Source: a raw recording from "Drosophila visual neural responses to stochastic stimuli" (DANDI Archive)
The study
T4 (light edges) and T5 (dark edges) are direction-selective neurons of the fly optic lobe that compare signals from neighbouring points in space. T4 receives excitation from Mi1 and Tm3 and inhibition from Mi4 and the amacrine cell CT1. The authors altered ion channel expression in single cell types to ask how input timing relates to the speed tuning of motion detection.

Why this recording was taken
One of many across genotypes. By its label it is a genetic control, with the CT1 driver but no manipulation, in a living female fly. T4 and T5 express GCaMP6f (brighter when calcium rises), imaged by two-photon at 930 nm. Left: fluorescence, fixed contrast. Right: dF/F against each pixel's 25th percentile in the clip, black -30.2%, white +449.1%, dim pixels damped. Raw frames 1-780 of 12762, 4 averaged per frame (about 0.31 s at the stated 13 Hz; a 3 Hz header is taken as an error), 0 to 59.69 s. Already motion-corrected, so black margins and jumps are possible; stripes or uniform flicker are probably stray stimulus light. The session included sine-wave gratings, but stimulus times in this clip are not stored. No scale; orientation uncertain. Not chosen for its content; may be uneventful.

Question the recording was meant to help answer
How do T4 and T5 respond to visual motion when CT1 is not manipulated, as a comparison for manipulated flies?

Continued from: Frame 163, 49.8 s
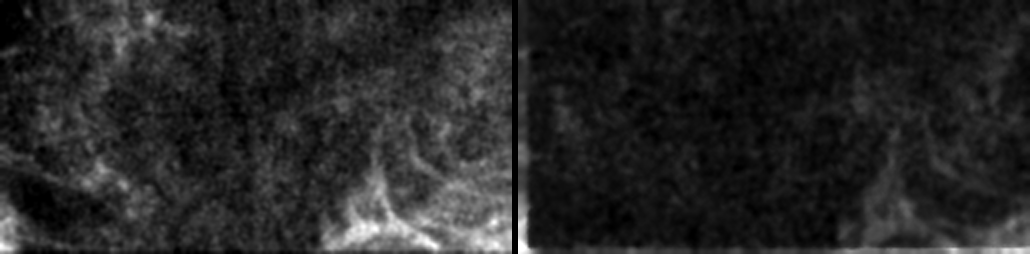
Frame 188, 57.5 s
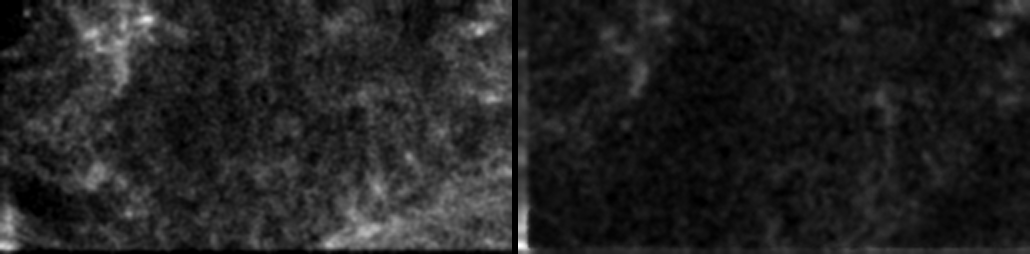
The T4/T5 population falls quiet for several seconds, then a few groups begin to respond weakly. By 52.3-53.5 s dF/F is near baseline almost everywhere, with little calcium entry in these cells, probably a pause between stimuli. The tent-shaped junction and curved neurites fade by 51.1-52.3 s and leave the oblique band most prominent, as calcium leaving the neurites or a small return of focus would do.

A faint, diffuse rise in mid-neuropil at 55.1-56.3 s is too weak to call a relay. Discrete spots in the upper corner on the band's side appear at about 57.2 s and are clearer by 57.5 s. They lie where the clip's first grouped response formed at 9.5-10.2 s, about 48 s earlier, so a stimulus sequence may be starting again. Upper-edge cells across the neuropil also brighten at 57.5 s, extending along a short process. The band changes little from 56.3 s, so a large focus shift is unlikely, though a thin upright process reappears near it and some movement may contribute. No sweep direction can be read yet.

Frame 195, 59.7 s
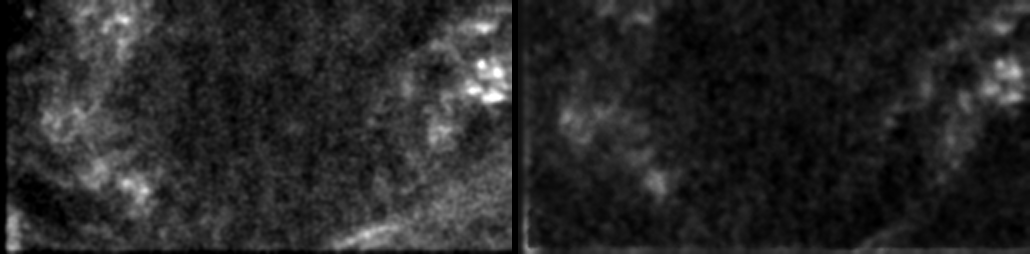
The T4/T5 population appears to repeat the response that opened the clip's activity. Spots in the corner on the oblique band's side brighten by 57.8 s, reach high dF/F by 58.2 s and hold their places through 59.7 s, as the same group did at 10.2-12.0 s. These cells or terminals probably receive continuing or repeated input, since GCaMP6f decay alone would not keep them so bright. A neighbouring group nearer mid-neuropil peaks at 58.5 s, dims at 59.1 s and returns at 59.4 s. Repeated input could pulse it, but one repeat cannot exclude focus changes.

Across the neuropil, the compact outer site that began the first sweep at 10.8 s flares again at 59.4 s. By 59.7 s it fades to a diffuse patch as sites closer to the band brighten, the same next step. The spatial pattern here best matches the one 48.6 s earlier, so the same stimulus is probably being shown again and a relay toward the band is starting, although the clip ends after one step. That cells respond at the same places and in the same order makes spontaneous activity unlikely. The upper-edge process had faded by 57.8 s, so it was a brief event.

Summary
T4 and T5 compute motion direction by combining inputs from neighbouring points in space; other work shows they are retinotopically arranged and sort their axons into four direction-specific layers. Here calcium crossed the neuropil in four ordered sweeps: two toward the oblique band at 10.8-13.5 and 23.7-25.2 s, and two away from it at 32.9-35.4 and 44.9-47.1 s. The full crossings took about 2-2.7 s. Sweeps in the same direction followed similar strips, while opposite sweeps used parallel strips with little overlap. Most sites crossed faded within about a second, as expected if an edge or bar briefly drove each receptive field. Between the sweeps of each pair, upper-edge sites pulsed about every 1.5 s, then every 2 s, each pulse tending to step outward, and other sites stayed active for seconds. Activity was low at about 27-32 and 50-56 s. The clip's end repeated its first response 48.6 s later, down to the site that starts the first sweep. Focus or tissue movement makes some changes uncertain, chiefly near the band at 24.9-26.8 s.

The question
Partly. With CT1 unmanipulated, T4/T5 responded locally and in sequence, and different cells carried the two directions of travel. Four other flies from the same kind of session, three of them controls, showed sweeps at nearly the same four times, so a shared stimulus drove them rather than spontaneous activity. Adjacent lobula plate layers are known to prefer opposite directions (PMC7069908), and the parallel strips fit that, but the layers were not identified. Single fronts look more like moving edges than a continuing grating, so this clip probably shows no speed tuning, and it cannot separate T4 from T5. It is one control fly and says nothing about CT1's effect without matched manipulated recordings.

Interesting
1. Sweeps in opposite directions used neighbouring strips. Two layers with opposite preferences are the likeliest cause; fairly sure of the separation, less of the layer identity. Map each site's preferred direction from stimulus times and compare it with a structural layer marker.

2. Sweeps in the same direction came about 12 s apart, and a diffuse background stayed raised between them in several flies. The screen may have stayed bright between a light edge and a dark edge, making the first sweep mainly T4 and the second mainly T5, since T4 prefers light edges and T5 dark ones (PMC7069908). Sure of the spacing, unsure of the cause. Check the stimulus log and repeat with T4-only and T5-only drivers.

3. The upper-edge pulses were much clearer here than in the other flies, so their pacemaker may be this fly's eye or body movement rather than the screen, or these cells may view a part of the stimulus the others did not. Sure of the rhythm, unsure of the cause. Film the fly, track the eyes, and image a structural red marker.

